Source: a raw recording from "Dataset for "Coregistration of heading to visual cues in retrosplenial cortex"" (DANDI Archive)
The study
The authors image calcium activity in posterior dysgranular retrosplenial cortex of awake, head-fixed mice in a round, air-floated chamber with visual cues on its wall, to ask how this cortex relates the sense of heading to visual landmarks.

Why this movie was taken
It is one of many recordings in the collection, not chosen for what it shows, and may be uneventful. Female mouse SKKS090 expresses GCaMP6s in excitatory neurons (Slc17a7-Cre; TITL-GCaMP6s); brightening reports calcium rises from firing. A motor turns the chamber (wall and floor) around the mouse; the wall pattern (stars and bars) repeats every 180 degrees. The clip is from the first rotation block, lit according to the protocol. Heading relative to the chamber is 105 degrees at 0 s and increases throughout; full turns back to the starting heading are completed at 19.1, 38.4 and 57.2 s. Cue positions were not recorded. One two-photon fluorescence panel, 1.36 µm per pixel, about 650 µm across; 150 frames, 0.4 s apart, 0 to 59.6 s (timed at 10 raw frames/s as in the paper; the file states about 20). Each frame averages 4 raw frames; only the central field is shown, lightly smoothed, with fixed contrast. Sideways motion is corrected, but focus shifts remain and bleaching is uncorrected. The view may be rotated or mirrored.

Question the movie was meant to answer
Does the activity of individual neurons vary with heading as the chamber turns, and if so, does it repeat within or across turns?

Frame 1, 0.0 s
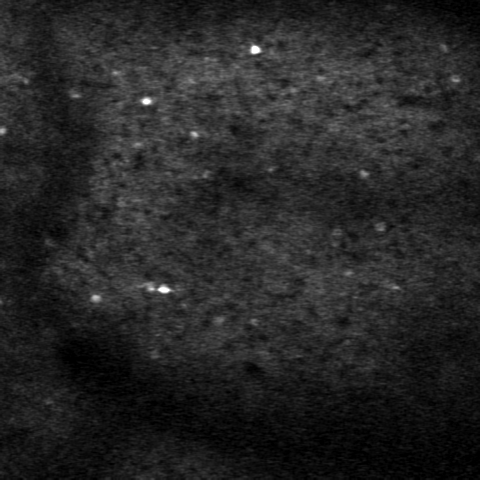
Excitatory neurons of the retrosplenial cortex are filmed here at cellular resolution in an awake mouse. Retrosplenial cortex receives visual input and head-direction signals (known from other work), so it is well placed to tie the sense of heading to landmarks. When a neuron fires, calcium enters through voltage-gated channels and binds GCaMP6s. The sensor brightens within a few hundred milliseconds and fades over a second or more, so a burst outlasts its spikes. Because the chamber turns around a fixed head, vestibular drive is absent; heading-related activity would have to come mainly from the moving walls and floor, or the animal's own movements. A cell driven by the pattern alone could fire twice per turn, since the pattern repeats every 180 degrees.

At 105 degrees, the population looks sparsely active. A few soma-sized spots, about 10–15 µm across, stand far above a dim mesh of neuropil, the mixed dendrites and axons. Fainter cells show as rings, as expected when GCaMP stays out of the nucleus. Broad dark bands are probably shadows of surface vessels, where activity would be hard to detect. One frame cannot tell firing cells from constantly bright, perhaps overfilled ones; only changes over time can.

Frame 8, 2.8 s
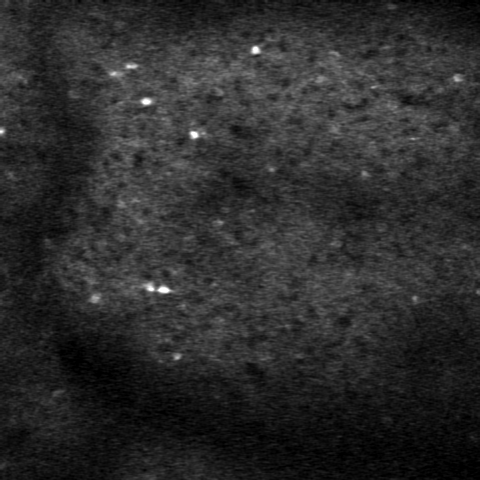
Different neurons have become active as the chamber turned roughly 50 degrees, and by 2.8 s a wider rise in activity is starting on top of this turnover. The dimmer member of the close pair brightened by about 1.6 s and stayed high. A cell near the lower vessel shadow appeared around 2.0 s, and two neighbouring small profiles near the upper vessel shadow brightened one after the other. One cell in the upper centre of the field faded over the first second or two, then jumped by 2.8 s to well above its starting level. A fast rise after a slower decline is what GCaMP6s shows when a cell fires a new burst.

Several other cells also dimmed until about 2.4 s, as when calcium is cleared, and turned upward at 2.8 s, including two of the brightest. The neuropil brightened by roughly an eighth over the same interval, probably because many local axons and dendrites became more active. The pattern of dark nuclei held through the dip, so a focus shift is unlikely to explain it. Heading tuning cannot be judged until these headings return.

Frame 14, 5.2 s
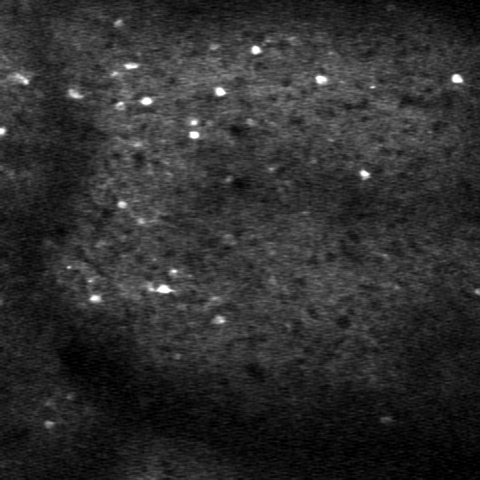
The population has recruited a much larger set of neurons, and the neuropil is rising with them. Between about 2.8 and 4.8 s, as heading passed from about 155 to 195 degrees, more than two dozen cells scattered across the field began to brighten or strengthened. The number of clearly bright cells grew from about half a dozen to nearly thirty. Some, such as the cell just above the bright one in the upper centre and another above it toward the field's upper edge, jumped within a frame or two at about 4.0 s. Others climbed until 5.2 s, as calcium does when spiking continues. The small cell beyond the lower vessel shadow peaked early and was already fading.

The dimmer member of the close pair and the cell near the lower shadow declined meanwhile, several bright cells barely changed, and the pattern of dark nuclei held, so firing explains this better than a focus shift.

Onsets spread over about two seconds in distant cells, together with brighter neuropil, suggest a shared input, either wall cues reaching a particular position or a bout of movement or arousal. Heading tuning predicts a repeat near 22–24 s; a response to the repeating pattern predicts another near 12.5–14.5 s.

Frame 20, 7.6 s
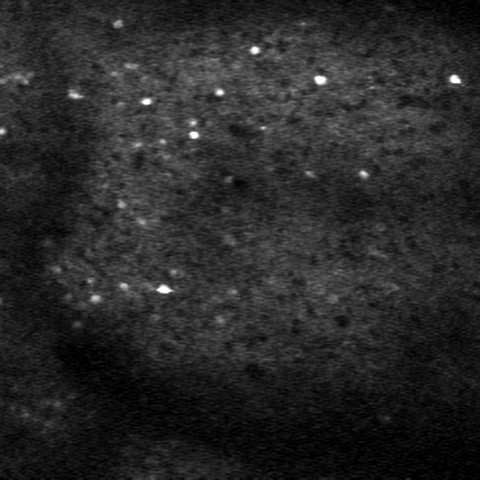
The group recruited near heading 180 degrees is falling quiet, and a smaller, different set of neurons is taking over as heading passes from about 203 to 248 degrees. Many recruited cells stayed bright until about 6.0 s and then faded over the next second or two, including the elongated cell near the upper vessel shadow and the one just above the bright central cell. Such a gradual fall is expected when spiking stops and calcium is cleared. Several of the brightest cells stayed nearly constant, which argues against a focus shift.

New onsets were staggered. A small cell beside the central pair rose by 5.6 s and a ring-shaped cell was brightest around 6.0–6.8 s. By 6.8 s a cell near the lower shadow and two small profiles in the middle of the field had appeared. Staggered onsets suit different heading or cue preferences better than one shared input, but a single pass cannot show this. Heading tuning predicts that these late cells return near 26 s; pattern responses could also recur near 16 s.

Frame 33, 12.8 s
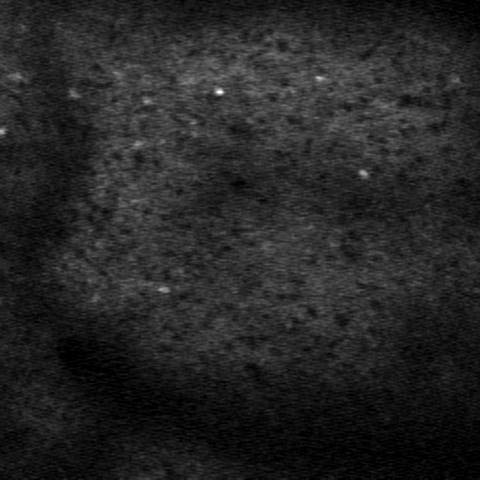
Most of the active neurons are going quiet as heading passes from about 248 to 346 degrees, but the decline is broken by a second, smaller rise at about 9–11 s, near 280–310 degrees. The lower cell of the upper central pair and one near the upper edge dimmed mainly by 8.8–10.4 s, while the brightest cell near the lower vessel shadow stayed high until about 10–11 s. Meanwhile several cells scattered across the field turned upward again, including one above the central pair, a smaller neighbour below the pair that peaked near 10.4 s, and one far across the field that nearly doubled. The neuropil rose slightly with them, so part of the population probably shared a renewed input.

After about 11.2 s nearly everything dimmed together, and by 12.8 s the neuropil was back to its level at the start. The pattern of dark nuclei stayed recognisable throughout, so a shared fall in firing, perhaps with falling arousal, explains the lull better than a loss of focus. The lower central cell, which jumped near 2.8 s, has not rebounded 180 degrees later, which weakens a simple pattern response in this cell.

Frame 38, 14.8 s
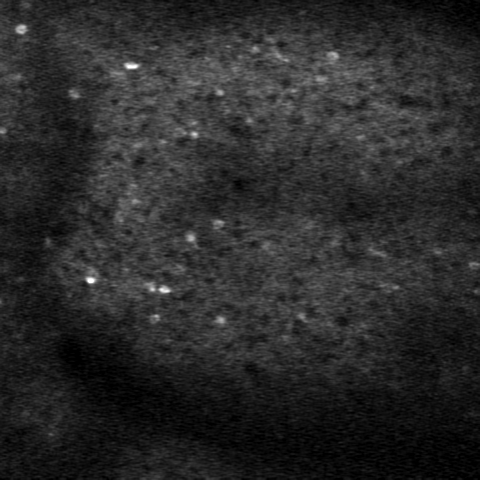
A scattered set of neurons is recruited again as heading passes from about 346 through 0 to 24 degrees, ending the lull. By 13.2 s a ring-shaped cell and a cell with a short process, probably a proximal dendrite, had appeared. A cell beside the lower vessel shadow then climbed steeply until about 14 s and stayed high, and others joined by 14.8 s. Meanwhile the two brightest cells of the quiet period faded, one nearly vanishing.

These staggered, opposite changes favour differences in firing, with slow falls as calcium clears. The pattern of dark nuclei showed no break, so a sudden change of focus is unlikely.

The onset falls close to 13.5 s, half a turn after the first recruitment, as a response to the repeating pattern predicts. The elongated cell near the upper vessel shadow was active both times. However, only about half of the clearly rising cells had also risen in the first wave; others, including the ring-shaped cell and the cell with the process, had been nearly silent then. One partial repeat could still be coincidental arousal or movement. Returns near 23 and 32–33 s would strengthen the pattern reading; a return only near 32–33 s would favour heading tuning.

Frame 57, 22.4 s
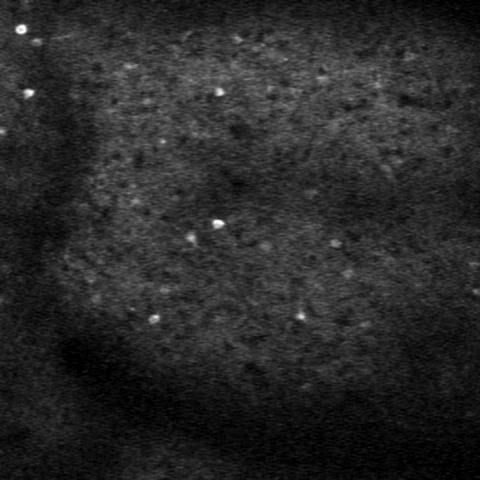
The active set of neurons turns over almost completely as heading passes from about 24 through 105 to 167 degrees. A cell midway along the upper field and the lower cell of the upper central pair jumped at about 16 s, and the close pair's brighter member had strengthened just before. All three then faded, and the bright cell near the lower shadow declined by 18.4 s.

At 18.4 s the neuropil blurred and different somata stood out, and another brief change of this kind came at 21.6 s. The tissue probably moved in depth each time, so those frames are weak evidence for firing. Between and after them the earlier texture returned, yet a new set stayed bright: a cell beside the vessel shadow, the ring-shaped corner cell and a cell in the middle of the field that strengthened further by 22.4 s. One small cell rose to a peak near 20 s and faded, so opposite changes at restored focus favour firing.

The mid-field cell is not the upper central cell that jumped at 2.8 s; the two lie about 125 µm apart. That upper central cell fired near 155 degrees on the first turn and near 50 degrees here, which does not fit one preferred heading. The broad recruitment predicted near 23 s has not yet appeared.

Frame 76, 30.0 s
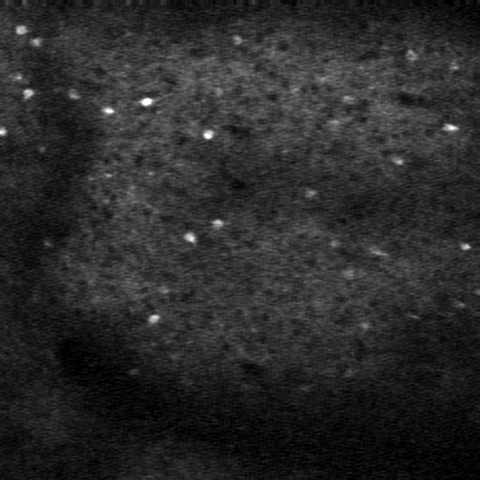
A smaller set of neurons is firing in staggered order as heading passes from about 167 to 308 degrees. The cell near the lower vessel shadow brightened by 23.6 s and stayed high past 28.8 s. Of two adjacent cells in the upper centre, about 19 µm apart, one began to rise at about 24 s and the other jumped at 25.2 s. The second then faded between 26 and 28 s while the first strengthened and stayed bright. Neighbours trading places while the tissue texture was steady favours separate firing. A cell near the upper shadow rose at 28.8–30.0 s.

At 24.8 s and again at 30.0 s the two mid-field cells reversed their relative brightness in the same way, a small cell beside the shadow strengthened, and the neuropil texture changed, so the tissue probably moved briefly in depth both times.

The broad recruitment expected near 23 s did not recur, which argues against heading alone driving it. The neighbour that faded is the upper central cell that had jumped near 2.8 and 16 s. Its three bursts came near 155, 50 and 220 degrees, which suits neither one preferred heading nor a strict half-turn repeat. Its partner had been almost silent until now.

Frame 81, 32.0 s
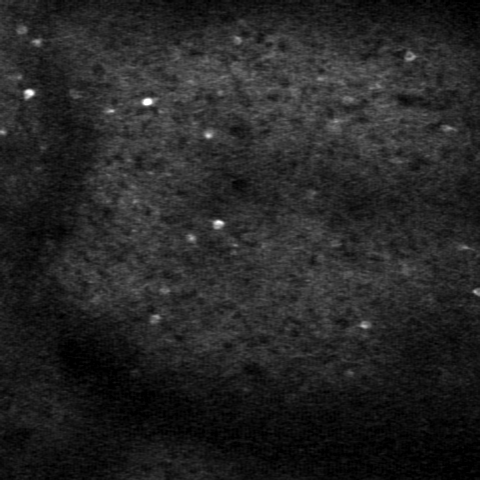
The end of a brief focus shift, followed by a fall in overall activity, explains most of what the neurons do as heading passes from about 308 to 346 degrees. From 30.0 to 30.8 s the tissue texture was altered, with the lower mid-field cell bright, its upper partner dimmed and a cell far across the field suddenly visible. By 31.2 s the usual texture was back: the lower cell dimmed, the upper one brightened and the far cell lost about half its signal. GCaMP6s normally clears over a second or more, so such sharp changes in distant cells within 0.4 s suggest the tissue moved back into its usual plane.

Slower changes are more likely to be firing. The neuropil fell by roughly a tenth between 30.4 and 32.0 s and kept falling after focus had returned, so population activity was probably easing. A cell at the edge of the field nevertheless grew brighter through 32.0 s. A cell in the lower field strengthened from 31.2 s, although its return to focus could explain this. No broad recruitment has begun by 32.0 s, although the predicted window is only just opening.

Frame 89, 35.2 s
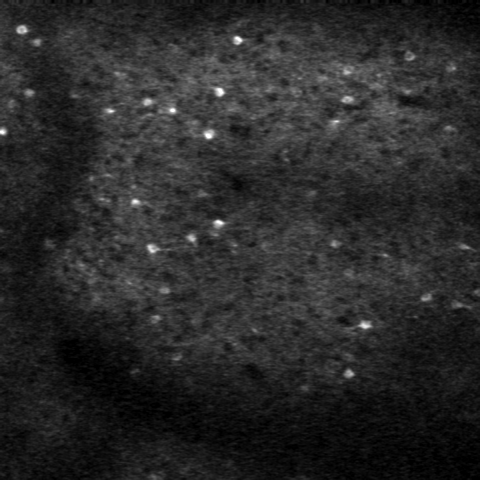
The population is recruiting a scattered set of neurons again, with brightening neuropil, as heading passes from about 346 through 0 to 45 degrees. A lower-field cell rose by 33.2 s. At 33.6–34.0 s the mid-field cells swapped brightness and the tissue texture changed, so gains in those frames may reflect focus. At 34.4 s the usual texture returned, and part of the jump in that frame is probably cells coming back into the plane. Cells in the upper field and near its edge, however, rose well above their level before the shift. A cell with a thin process, probably a proximal dendrite, then appeared by 35.2 s after being silent until now. Meanwhile two bright cells by the upper shadow faded over seconds, as when calcium clears. Opposite changes at similar focus favour firing.

A lull and recruitment came one turn earlier, though this one peaks about a second later than a strict repeat predicts and involves many different cells. The process-bearing cell is not the one that appeared at 13.2 s: both are visible at 35.2 s, about 55 µm apart. Absence near 23 s still favours heading tuning over a simple pattern response, but with so few shared cells, and movement of the tissue just before, movement or arousal is a stronger rival.

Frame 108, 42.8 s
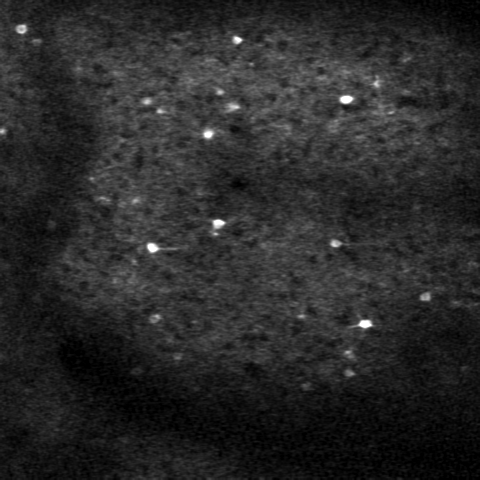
The active set peaks and then narrows to fewer, very bright neurons as heading passes from about 45 to 189 degrees. Roughly thirty cells were bright near 36 s, and the neuropil stayed raised until about 37–38 s. One cell in the upper field climbed to near the top of the display range by about 36–37 s and held there, so it probably kept spiking. A neighbour nearer the edge peaked around 37.6 s and faded. Several smaller cells recruited earlier dimmed by 39.2 s. One in the upper centre stayed bright until then and declined over about three seconds, while an adjacent cell appeared by 41.6 s.

The upper mid-field cell dipped around 37–38 s and recovered without any change in tissue texture. Its former lower partner faded steadily and was almost gone by 42.8 s, while a different small profile directly beneath the bright cell became visible. Slow opposite changes at steady focus favour firing.

The process-bearing cell was near its brightest at 42.8 s, having stayed active over more than a third of a turn since it appeared, which argues against narrow heading tuning in this cell. The broad recruitment seen near 180 degrees has still not returned, making movement or arousal a likelier cause.

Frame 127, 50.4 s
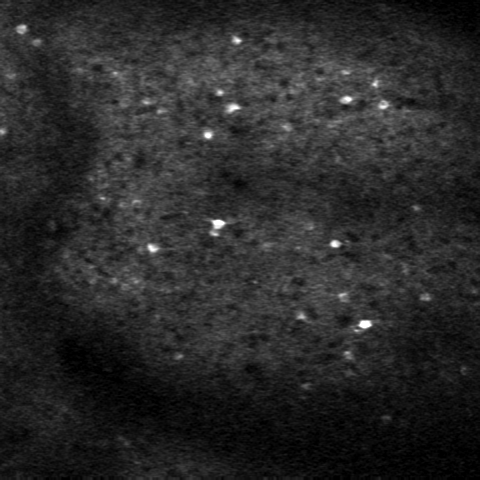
The active set is turning over gradually as heading passes from about 189 to 335 degrees, without a broad recruitment. A cell in the upper centre strengthened in steps to a high level by about 46 s, near 250 degrees, and stayed bright. Two neighbouring small cells toward the vessel shadow stood out most at about 45–46 s and then faded. The very bright upper-field cell slowly lost signal after about 48 s, as expected when spiking slackens and calcium clears. The tissue texture showed no break, so firing probably explains these trends better than focus.

The riser is not either of the neighbours that traded places at 25–28 s. The partner that strengthened then lies about 50 µm away and has stayed bright ever since, through all headings. So the rise near 250 degrees is no evidence of repetition across turns, and the long-bright neighbour shows no sign of heading tuning in this interval.

By 50.4 s a ring-shaped cell beside the fading upper-field cell had switched on within about a second, and a lower-field cell had appeared. Both came at steady focus and are probably firing. If heading matters, recruitment should grow between about 51 and 54 s.

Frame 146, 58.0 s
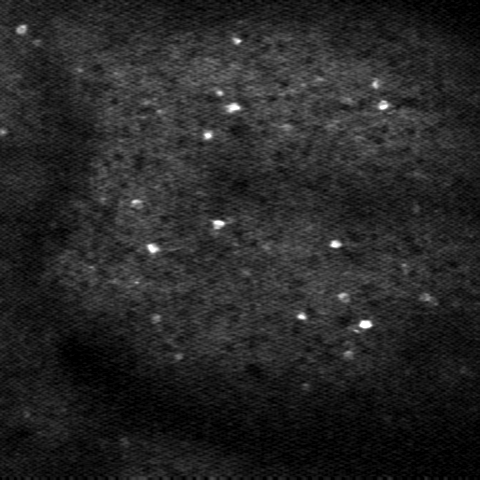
A small set of neurons, rather than a broad scattered group, is recruited as heading passes from about 335 through 0 to 120 degrees. The ring-shaped cell was already bright by 50.8 s, and the lower-field cell stepped up at about 52 s, near 5 degrees; both were very bright at 54.4 s. The neuropil and several dim cells brightened only briefly near 54 s. The lower-field cell had partly faded by 58.0 s, and the ring cell had begun to dim. Another small lower-field cell appeared at 54.4 s, peaked within a second and faded, while a bright cell beside the ring cell declined over seconds, as calcium does once firing slackens.

The lower-field cell is not the one that rose at 33.2 s. That neuron lies about 100 µm away and stayed silent through these headings, so it did not repeat its firing one turn later. With a weak population response as well, a shared heading or cue drive is less convincing.

Two other cells dimmed while these were bright and recovered by 58.0 s. The tissue texture was steady throughout, so opposite firing changes are likelier than a focus shift.

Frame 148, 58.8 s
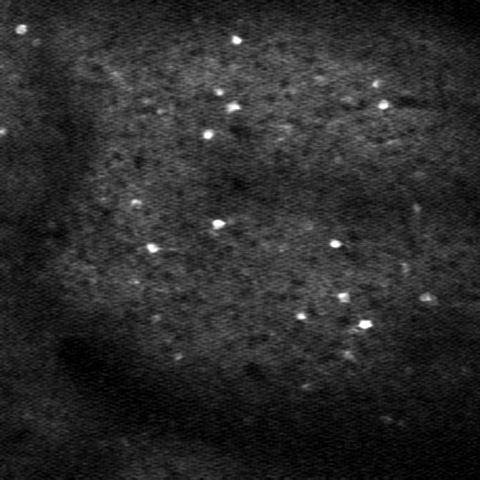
A brief, widespread rise in signal, most likely a small burst of activity, is what the neurons show as heading passes from about 120 to 135 degrees. Little changed until 58.4 s. At 58.8 s a lower-field cell above the very bright one brightened by about two-thirds, a cell near the upper edge strengthened, and fainter profiles appeared elsewhere, including in the lower vessel shadow and as a short streak, possibly a dendrite. The neuropil brightened in the same frame by roughly a tenth. GCaMP6s rises fast enough for bursts to produce such gains within 0.4 s.

The pattern of dark nuclei did not change, unlike at 18.4 or 33.6–34.0 s, so a focus shift is not needed to explain the gains. Neuropil flickers of similar size have come and gone several times since 36 s. Most of the brightest cells held nearly steady, partly because they were already near the top of the display range. Input shared across the population is therefore a better reading than new tuning at this heading, and one frame cannot establish a heading preference.

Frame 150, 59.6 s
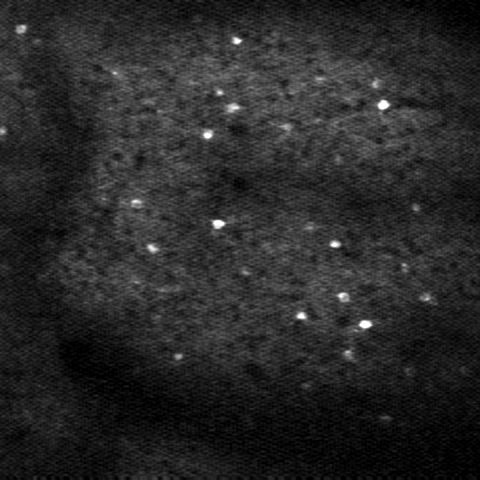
A few neurons are changing in opposite directions as heading passes from about 135 to 150 degrees, with no broad recruitment. The ring-shaped cell near the tip of the upper vessel shadow brightened mainly by 59.6 s, consistent with a new burst. The process-bearing cell to one side of the mid-field cell dimmed in two steps, as when calcium clears. The mid-field cell and the very bright lower-field cell held steady. The lower-field cell above that one kept most of its 58.8 s gain, as expected after a real calcium rise, although the streak seen then has shrunk to a spot.

Across about three turns, sparse neurons clearly varied as the chamber turned, but no cell showed a convincing return at the same heading on every turn. Most cells that were active on the first turn stayed dark later, and several of those bright now have stayed bright through nearly all headings for 15 seconds or more. Half-turn repetition was not sustained. The tissue texture has also changed gradually since the start, so part of this turnover may be slow movement in depth. Separating heading from movement, arousal and focus would require traces from tracked cells over more turns.

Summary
Excitatory retrosplenial neurons fired sparsely in this movie, and the active set kept changing while the chamber turned about three times. GCaMP6s follows spiking through calcium entry, rising quickly and fading over seconds, so staggered rises and slow falls in separate cells probably reflect different firing. Between 2.8 and 4.8 s, near 155–195 degrees, more than two dozen scattered cells and the neuropil rose together, then faded from about 6 s. A smaller rise came at about 9–11 s, followed by a lull at 12.8 s. Scattered recruitment followed at 13.2–14.8 s and again, with brighter neuropil, at about 33–37 s, both near or just past 0 degrees, but it was weaker at 51–54 s. From the third turn, several cells stayed bright for many seconds, and most of the set at 50.4 s was still active at 59.6 s. Brief changes in tissue texture at 18.4, 21.6, 24.8, 30.0–30.8 and 33.6–34.0 s, with brightness swaps between cells, suggest that the tissue moved in depth at those moments. Texture also changed gradually across the minute, so slow drift may add to the turnover.

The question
Individual neurons varied as heading changed, but the movie does not show that they varied with heading. Firing differences are seen best in staggered, opposite changes at steady focus, at 5.6–7.6, 25–28 and 52–58 s. Repetition was not found: averaged over the 100 brightest cells, activity showed no peak in similarity after either a half or a full turn, though three turns with drift are a weak test. Of about thirty cells bright at 5.6 s, only three or four were bright at the same heading one or two turns later. A cell in the upper centre burst at 2.8, 16 and 25 s, near 155, 50 and 220 degrees. The rises near 260 degrees at about 27 and 46 s, and just past 0 degrees at 33 and 52 s, were in different cells. The first recruitment had a partial half-turn echo near 13.5 s, but did not return near 23 or 42 s. Nearly opposite headings shared most cells (50.4 and 59.6 s). Heading alone therefore does not explain the activity, though focus drift could hide tuning.

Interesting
1. Several cells, including a mid-field one and a lower-field one, were bright at both 50.4 and 59.6 s, though nearly absent or faint at 0.0 and 12.8 s. This could be sustained firing in a changed brain state or a lasting shift in depth. The texture at the end resembled the start less than in another mouse's recording with a still chamber, which favours some drift. Confidence that the set changed: high; cause: low. Volumetric imaging with a calcium-independent red marker would separate these.

2. The recruitment at 2.8–4.8 s did not recur at its heading, so it may mark a movement or arousal bout. In another mouse, whose chamber stayed still, equally broad or broader bursts came several times a minute, so turning is not required for them. Confidence: high that firing rose, low on cause. Recording pupil, whisking and running across repeated starts, including in darkness, would test it.

3. Two adjacent cells in the upper centre, about 19 µm apart, traded brightness at about 25–28 s under steady focus, and only one of them had fired on the first turn, so neighbours may carry different signals. Confidence: moderate. Tracking both across many turns, with known cue positions and subtraction of neuropil signal, would test whether their preferences differ.

